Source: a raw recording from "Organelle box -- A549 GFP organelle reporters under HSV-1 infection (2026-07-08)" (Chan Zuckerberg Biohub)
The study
Live A549 human lung adenocarcinoma cells, each well carrying one GFP-tagged organelle marker (SEC61B, TOMM20, TOMM70, PEX3 or ATP1B3), are left uninfected or given mCherry-tagged herpes simplex virus 1 (HSV-1) at MOI 3 and imaged on a spinning-disk confocal.

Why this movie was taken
It is one of 32 infected fields (wells B4, C4) filmed with the peroxisome marker PEX3, alongside 18 uninfected control fields (A4, D4), in a collection following organelles during infection. It was not chosen for what it shows and may be uneventful. Top left: GFP-PEX3, maximum projection that may not span the cells' whole depth. Top right: label-free phase reconstructed from brightfield, one plane. Bottom left: the virus's mCherry, which fills infected cells, one plane. Bottom right: Hoechst (DNA), one plane. There are 7 frames, at 0, 3, 6, 9, 12, 15 and 18 h after virus was added; 0.351 µm per pixel. Cells can move, divide or detach unseen between frames. Fluorescence is reduced in size, with gamma 0.7 and fixed contrast; the brightest parts can saturate. Bleaching, drift and focus are not corrected.

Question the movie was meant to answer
Over 18 h after virus is added, do the peroxisome signal, cell shape, viral mCherry and nuclei change, and if so when and in which cells?

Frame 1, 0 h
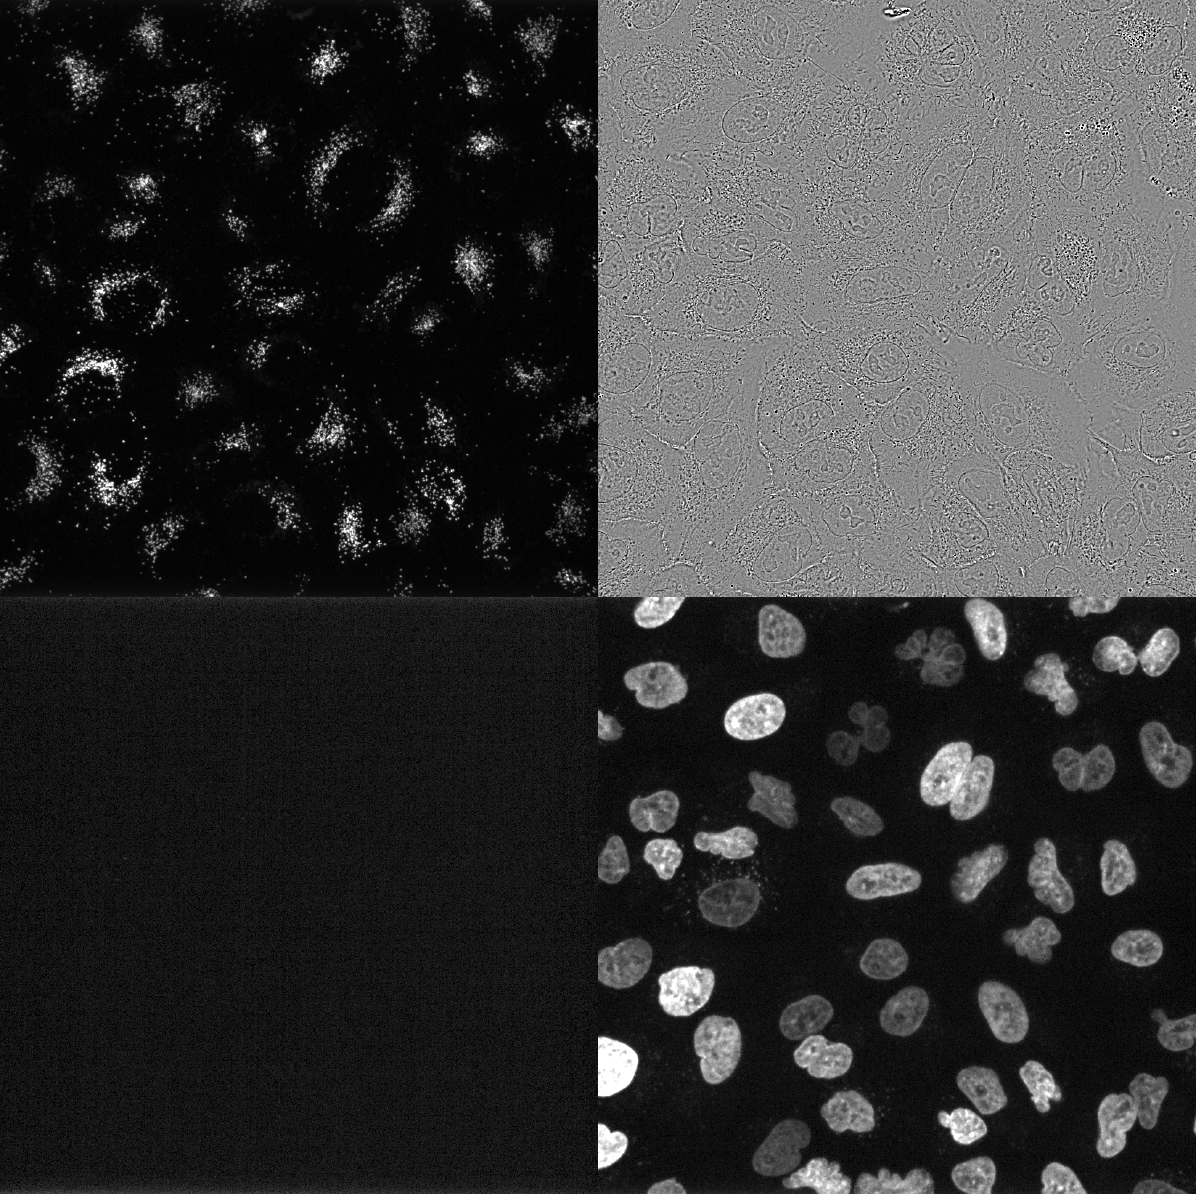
These A549 lung carcinoma cells carry GFP on PEX3, the peroxisomal membrane protein that docks PEX19 as it delivers newly made membrane proteins. Peroxisomes shorten very-long-chain fatty acids, handle hydrogen peroxide, help make plasmalogens and host antiviral MAVS signalling. HSV-1 delivers its DNA to the nucleus, where replication compartments can displace host chromatin. In other work, herpesviruses including HSV-1 increased peroxisome numbers, probably to supply envelope lipids, so number, brightness and position are all worth following. At MOI 3, random delivery would put at least one infectious particle in about 95% of cells, though timing may differ.

At 0 h the cells are still at baseline. No cell shows mCherry above background, as expected before viral genes are expressed. Peroxisomes are separate puncta gathered beside nuclei, some in crescents around them, with a few scattered outward; PEX3 signal varies between cells. The cells are flat, spread and adherent, with granular cytoplasm and visible nucleoli. Hoechst shows textured interphase chromatin, but many nuclei are lobed and a few are split into petal-like clusters. This abnormality precedes viral expression, so it probably reflects earlier faulty divisions or stress in this aneuploid line, and later lobed nuclei cannot by themselves be blamed on HSV-1.

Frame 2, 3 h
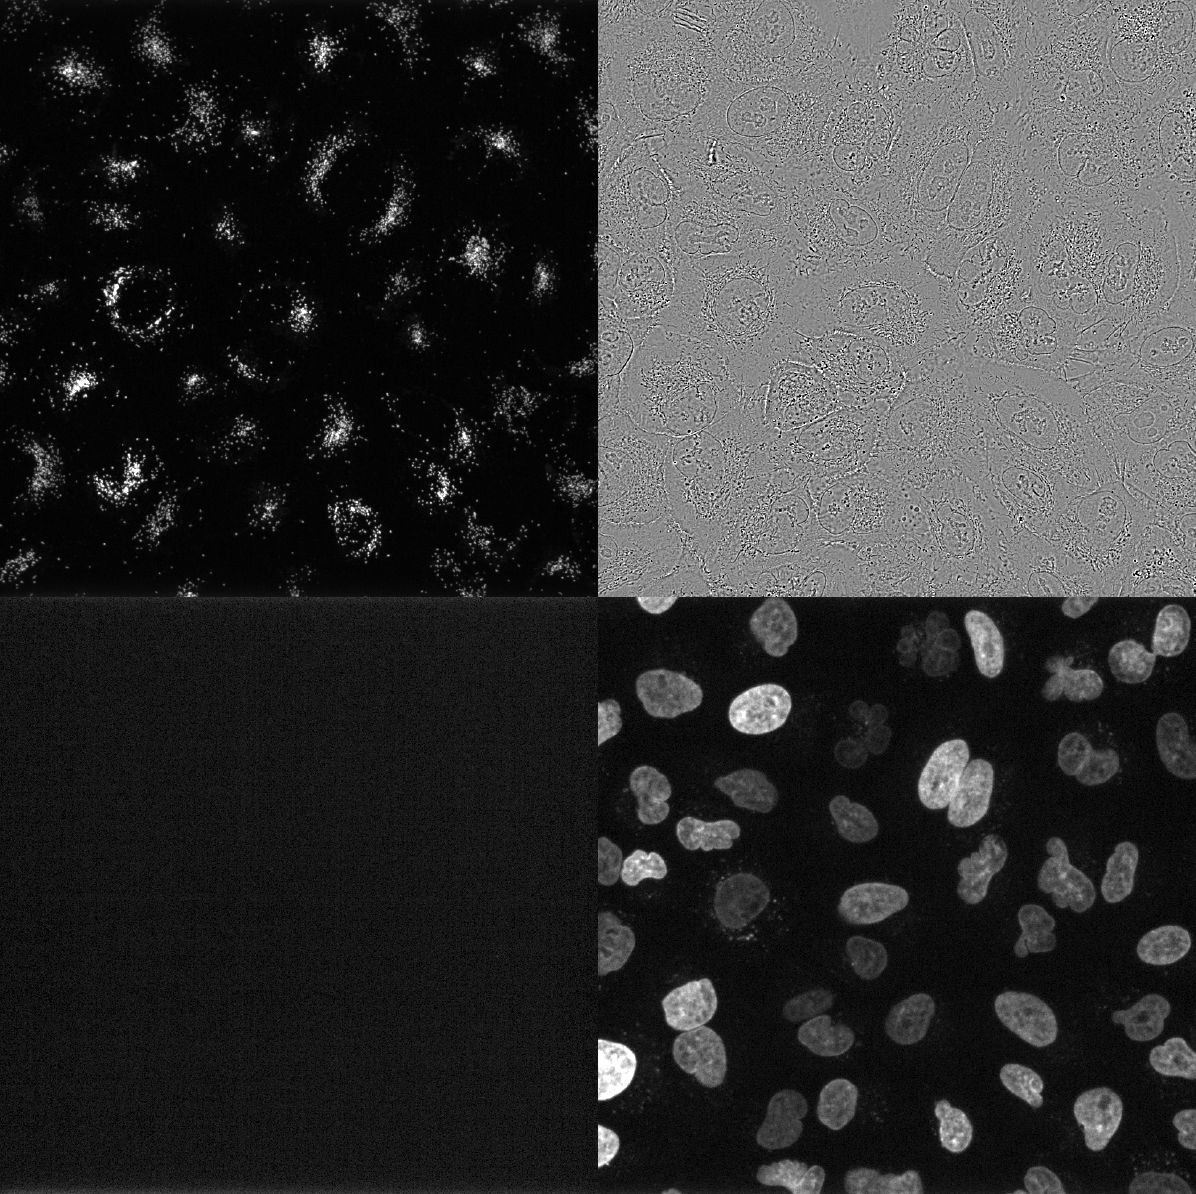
The cells are still in the silent early phase: no cell shows mCherry above background. In other work, HSV-1 DNA is in the nucleus and immediate-early genes are running within about 3 h, so infection may be under way while the reporter is still too scarce or immature to detect.

Most cells remain spread and motile, bringing some nuclei into contact, but one near the middle of the layer has pulled in its edges and become compact. This could be an early viral effect or ordinary shape change.

Peroxisomes mostly stay as perinuclear puncta, with no consistent rise in number or brightness. Individual cells rearrange them in opposite directions: one compact cluster opens into a ring around its nucleus, while another cell's crescent draws into a tight clump. This is probably ordinary microtubule-based transport accompanying cell movement.

Several ragged or lobed nuclei have smoother outlines, so nuclear shape is partly changeable, although one optical plane may exaggerate this. Chromatin keeps its interphase texture. Many nuclei give weaker Hoechst signal, as they also do in uninfected fields, so bleaching or dye loss explains at least part of it.

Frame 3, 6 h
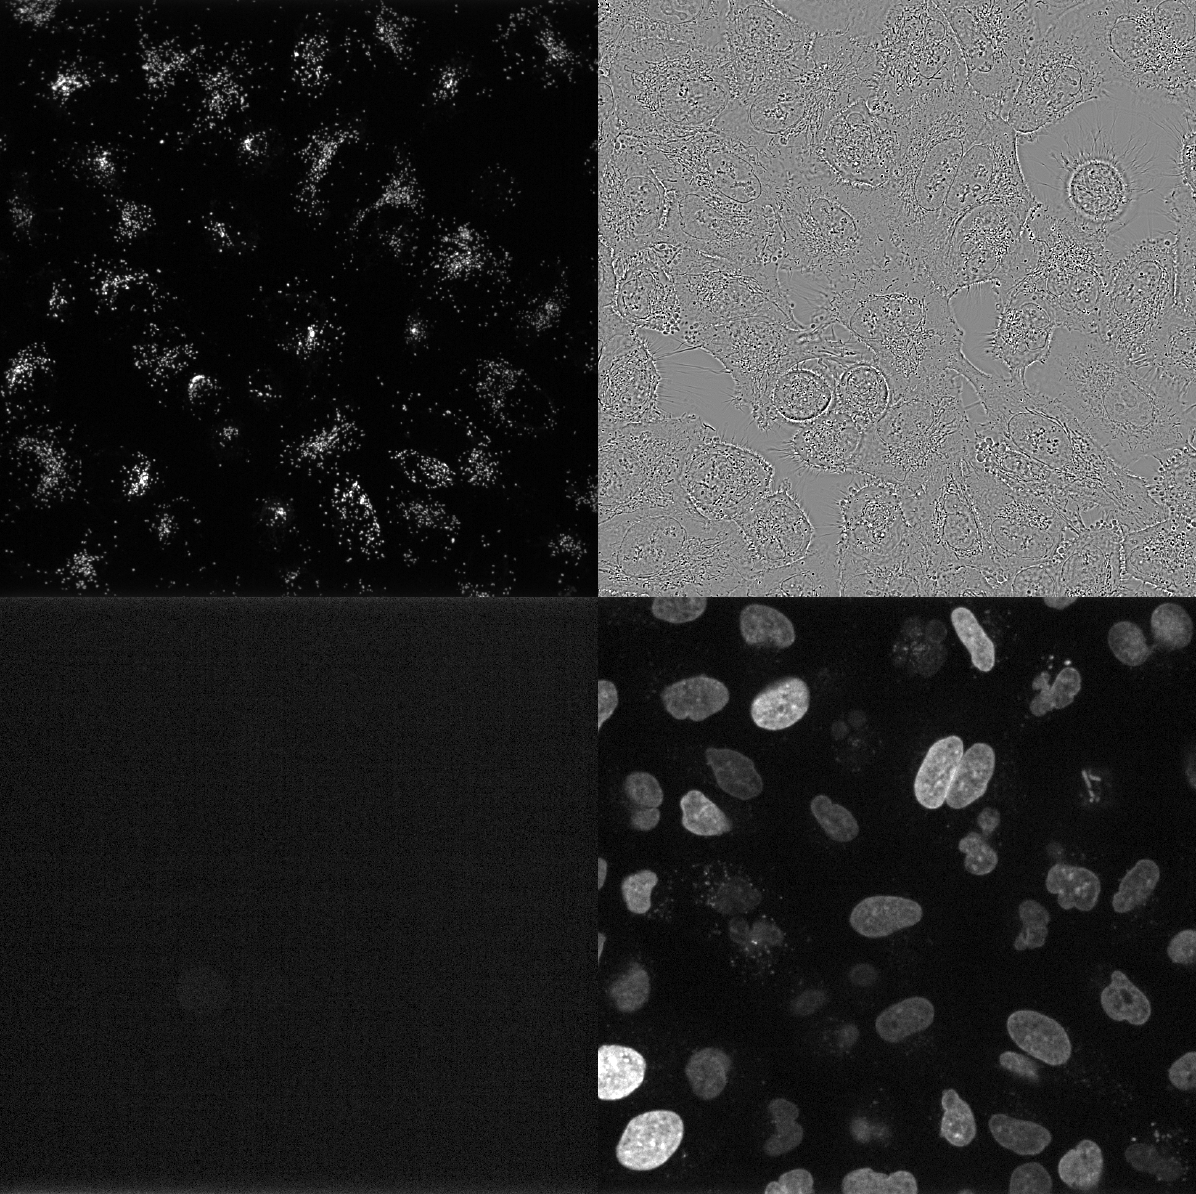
Viral gene expression has become detectable: one rounded cell, at the site of the cell that was already compact at 3 h, shows weak mCherry, and a second rounded cell beside it is barely above background. Contraction therefore appears to precede detectable reporter in the first cell. Its PEX3 signal forms a bright crescent along one side, probably because rounding packs existing peroxisomes together.

The cell layer is losing its spread. Gaps open between cells, and edges pull back leaving thin retraction fibres, implying weaker adhesion or stronger contractility. Uninfected fields instead gain cell cover over these hours, so an early HSV-1 effect, before mCherry is detectable in most cells, is the likelier cause.

Peroxisomes have loosened slightly from perinuclear clusters into wider fields of separate puncta. Uninfected cells loosen theirs by a similar amount, so this need not be viral. Total PEX3 signal is about a quarter below its 0 h level, with no increase in puncta beyond a few per cent.

One isolated round cell holds condensed, rod-like chromatin, so it is probably in mitosis, its retraction fibres anchoring it. Most other nuclei keep interphase texture; several very faint ones may lie outside the plane.

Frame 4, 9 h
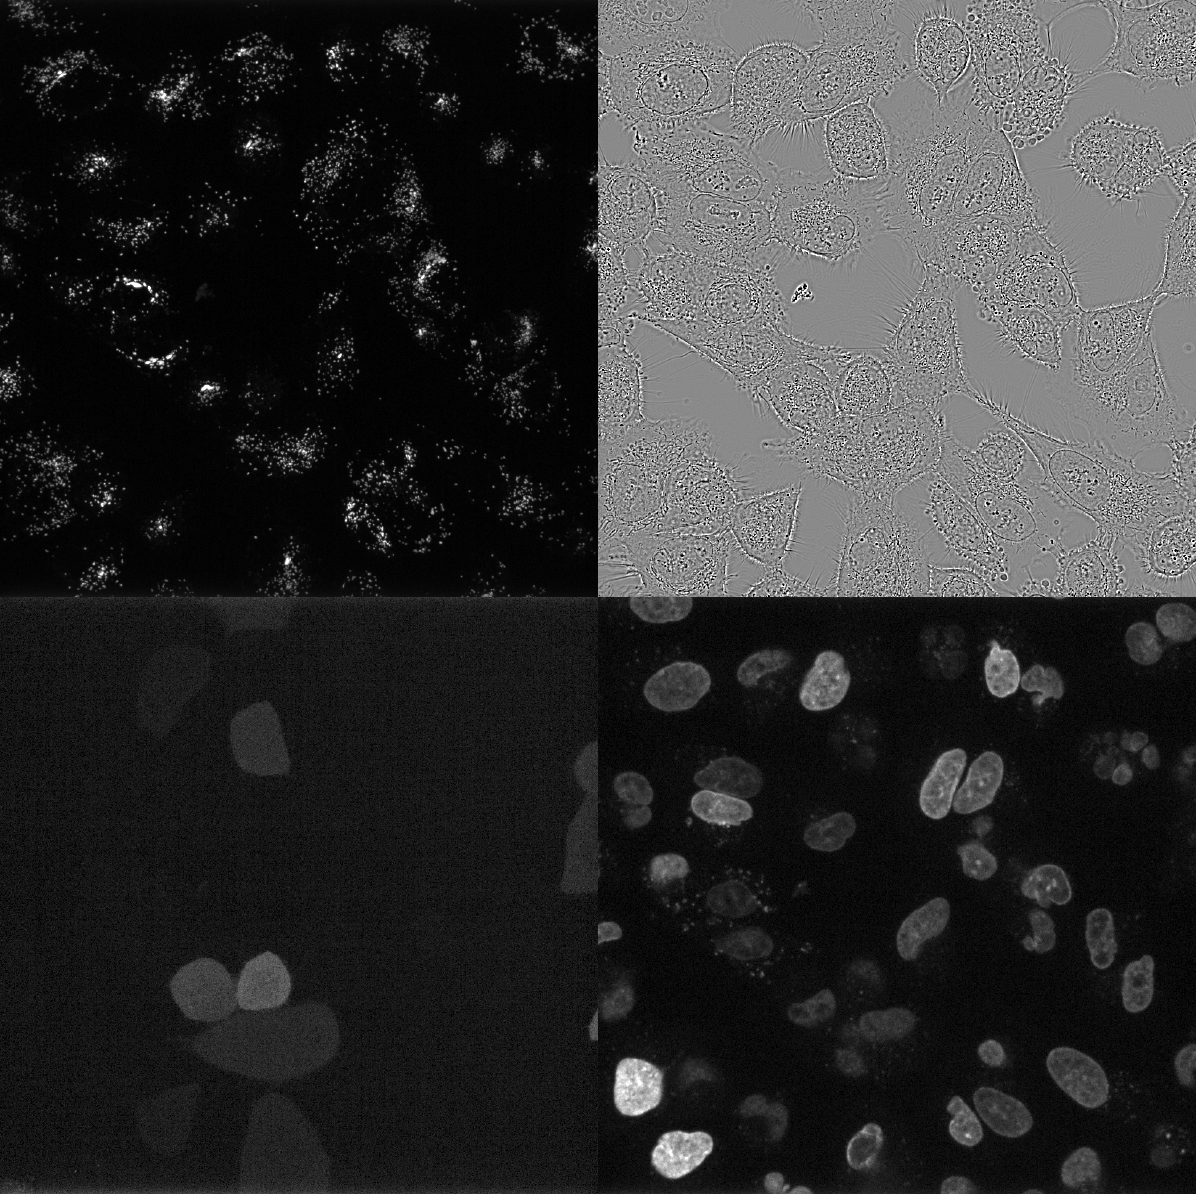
Viral gene expression is now spreading through the layer, though not in step: about a dozen cells carry detectable mCherry. The rounded neighbour that was barely above background at 6 h is now brighter than the first positive cell. Compact cells are brightest, partly perhaps because thicker cells hold more mCherry in the plane, while several spread cells are weakly positive.

Gaps have widened and retraction fibres multiplied, around negative cells too; uninfected layers keep filling in, so infection still below detection is the likely reason.

PEX3 signal has fallen to about 60% of its 0 h level and fewer puncta are detected, a loss uninfected fields do not share. Peroxisomes have also regathered in several cells. The most striking bright arcs surround two faint nuclei in an mCherry-negative area, so clustering does not require detectable reporter.

One mCherry-positive cell near the bottom has rim-weighted chromatin, possibly displaced by replication compartments, but some negative nuclei look similar.

The mitotic cell has apparently respread with a cluster of small nuclei, supporting faulty division as a source of the fragmented nuclei, if it is the same cell.

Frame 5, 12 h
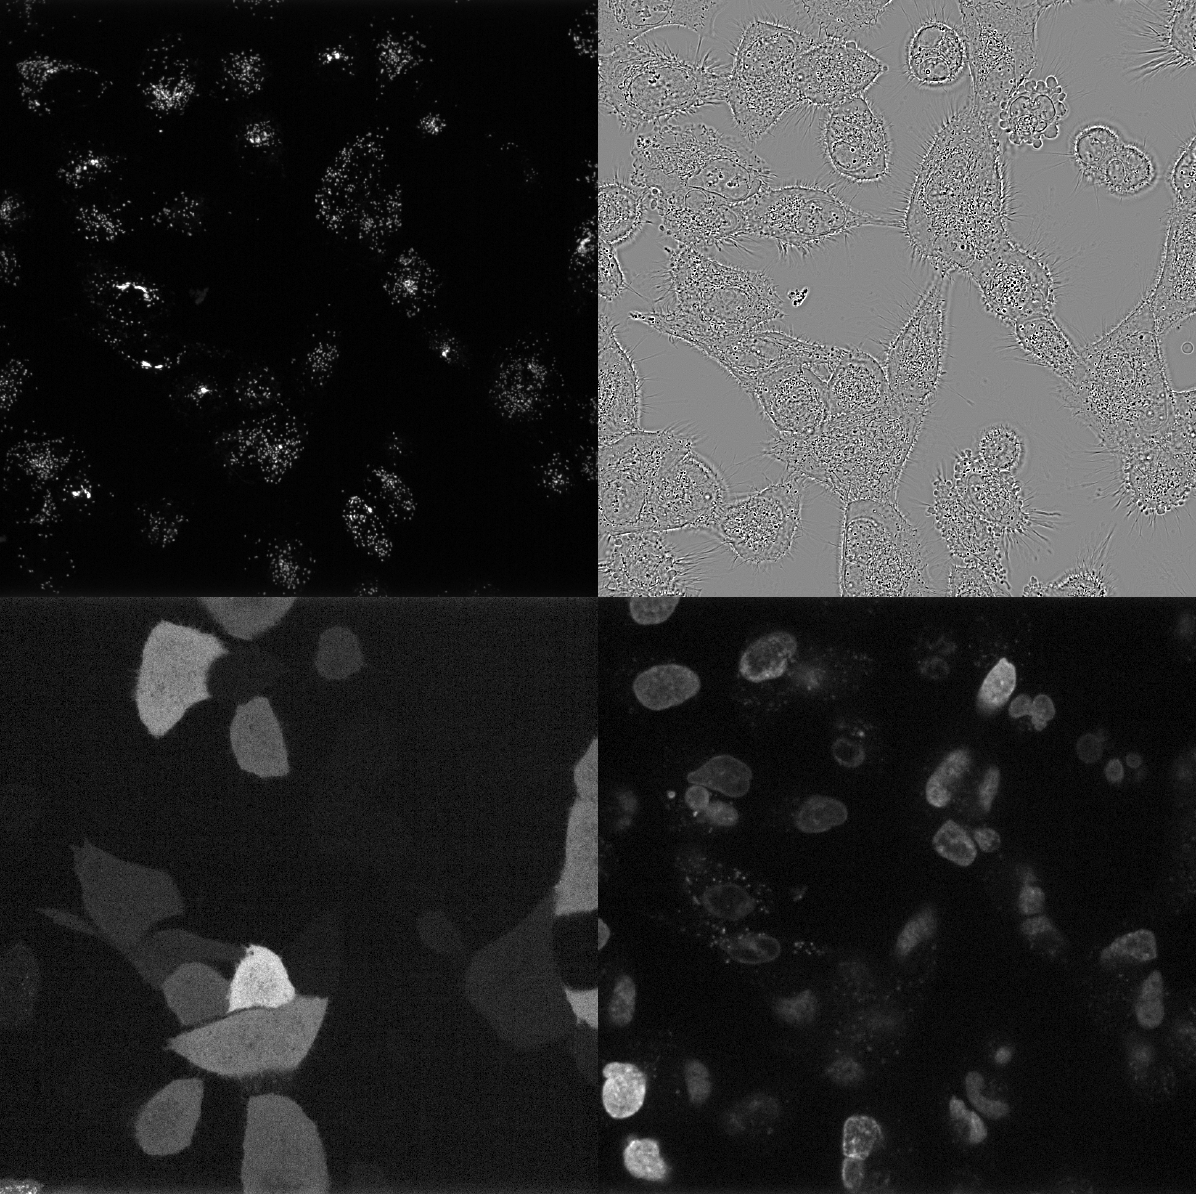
Viral gene expression is accelerating: about 20 cells now show clear mCherry, several more are just above background, and most that were weak at 9 h have brightened. Individual cells differ in pace. One spread cell near the top overtakes a neighbour that led it, while the first positive cell barely changes, so early onset does not guarantee high output.

PEX3 is being lost as well as rearranged: total signal is below half its 0 h level, and detectable puncta have dropped by roughly 40%. Uninfected fields keep their signal and gain puncta, so bleaching alone does not explain the fall. Less PEX3 production under viral host shutoff, turnover, or rounded cells rising beyond the imaged depth could. The cells around the persistent PEX3 arcs are now weakly positive, so there clustering preceded detectable reporter.

Retraction continues, but not in proportion to mCherry. One cell is rounded and blebbing and another has contracted into a smooth doublet, both without clear mCherry; early infection, stress or death could explain them. The brightest cells remain attached.

A few mCherry-positive cells have rim-weighted Hoechst, including one nucleus that is now a ring, consistent with chromatin displaced by replication compartments. Many other nuclei are blurred, so focus limits that reading.

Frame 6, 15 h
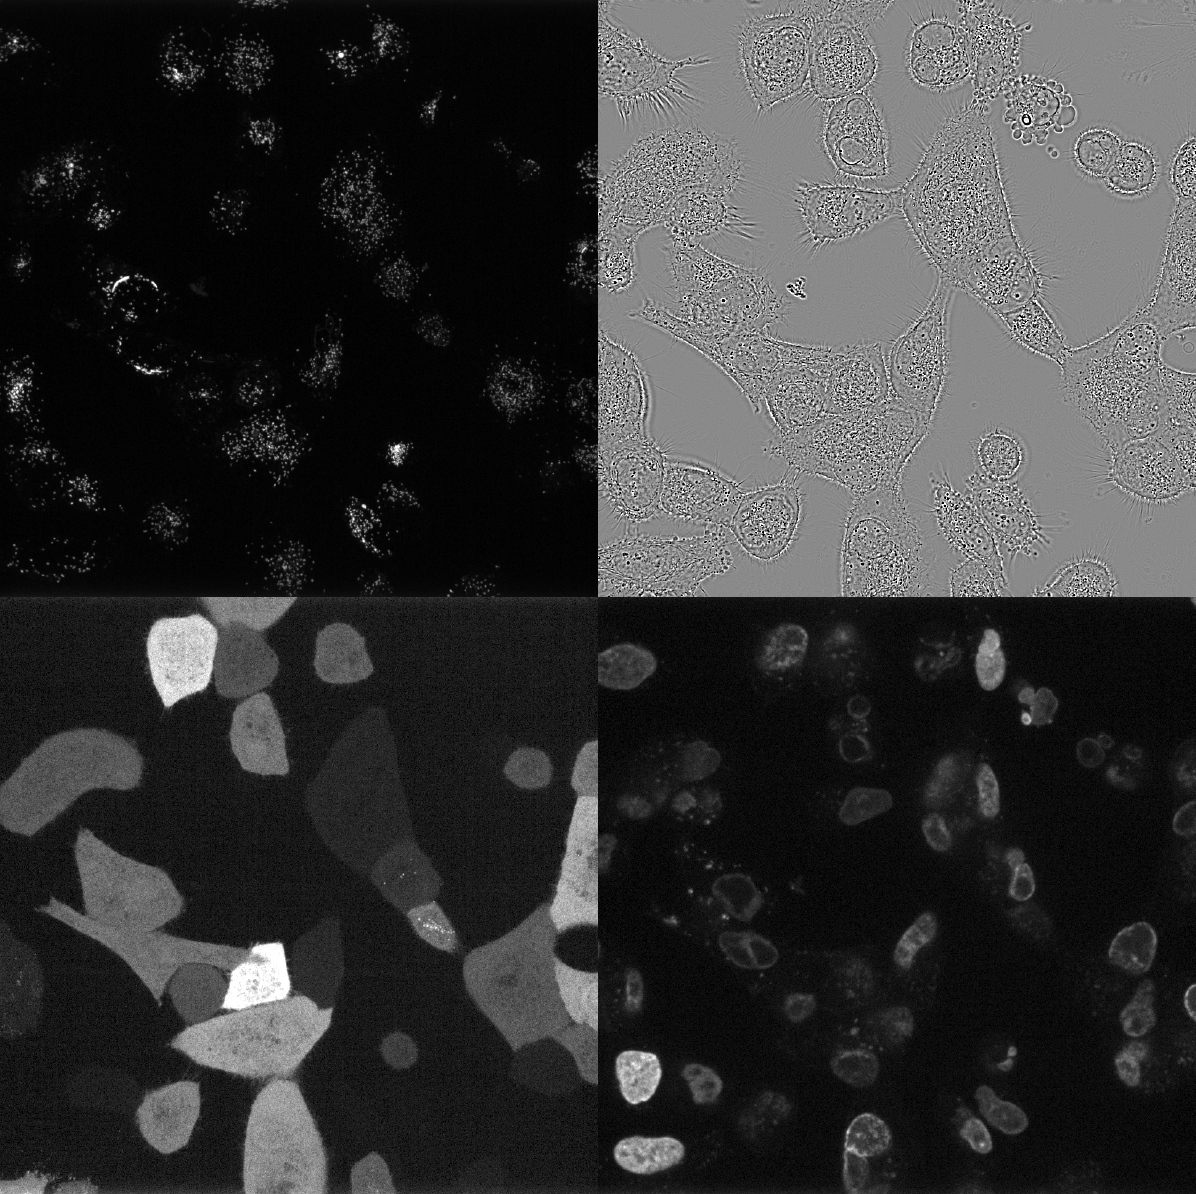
Viral gene expression now reaches most of the layer: about 30 cells show mCherry. Late starters are catching up, including the large central cell and the pair around the PEX3 arcs, while some early ones plateau, perhaps reflecting entry time or viral dose. One half of the smooth doublet is clearly positive and the other barely above background, so it is probably two cells at different stages. The blebbing cell remains negative.

Rim-weighted chromatin is commoner in positive cells, while two negative cells at lower left keep bright, textured nuclei. This strengthens the case for displacement by replication compartments. The doublet's dimmer half already has a ring-like nucleus, so displacement can be advanced while reporter is scarce.

The first positive cell has lost about two thirds of its 9 h PEX3 signal while its mCherry holds steady, leaving a few puncta over a faint haze. The PEX3 arcs have become thinner and smoother, hugging two hollowed nuclei; peroxisomes may be trapped against the envelopes. Conversely, one small cell disperses its clump as mCherry rises and forms bright puncta, possibly viral protein assemblies or lysosomes. Peroxisomes pack tightly in a newly positive round cell with small nuclear fragments, possibly dying. A weakly positive spindle-shaped cell shows faint PEX3 loops, perhaps tubular peroxisomes or PEX3 in other membranes.

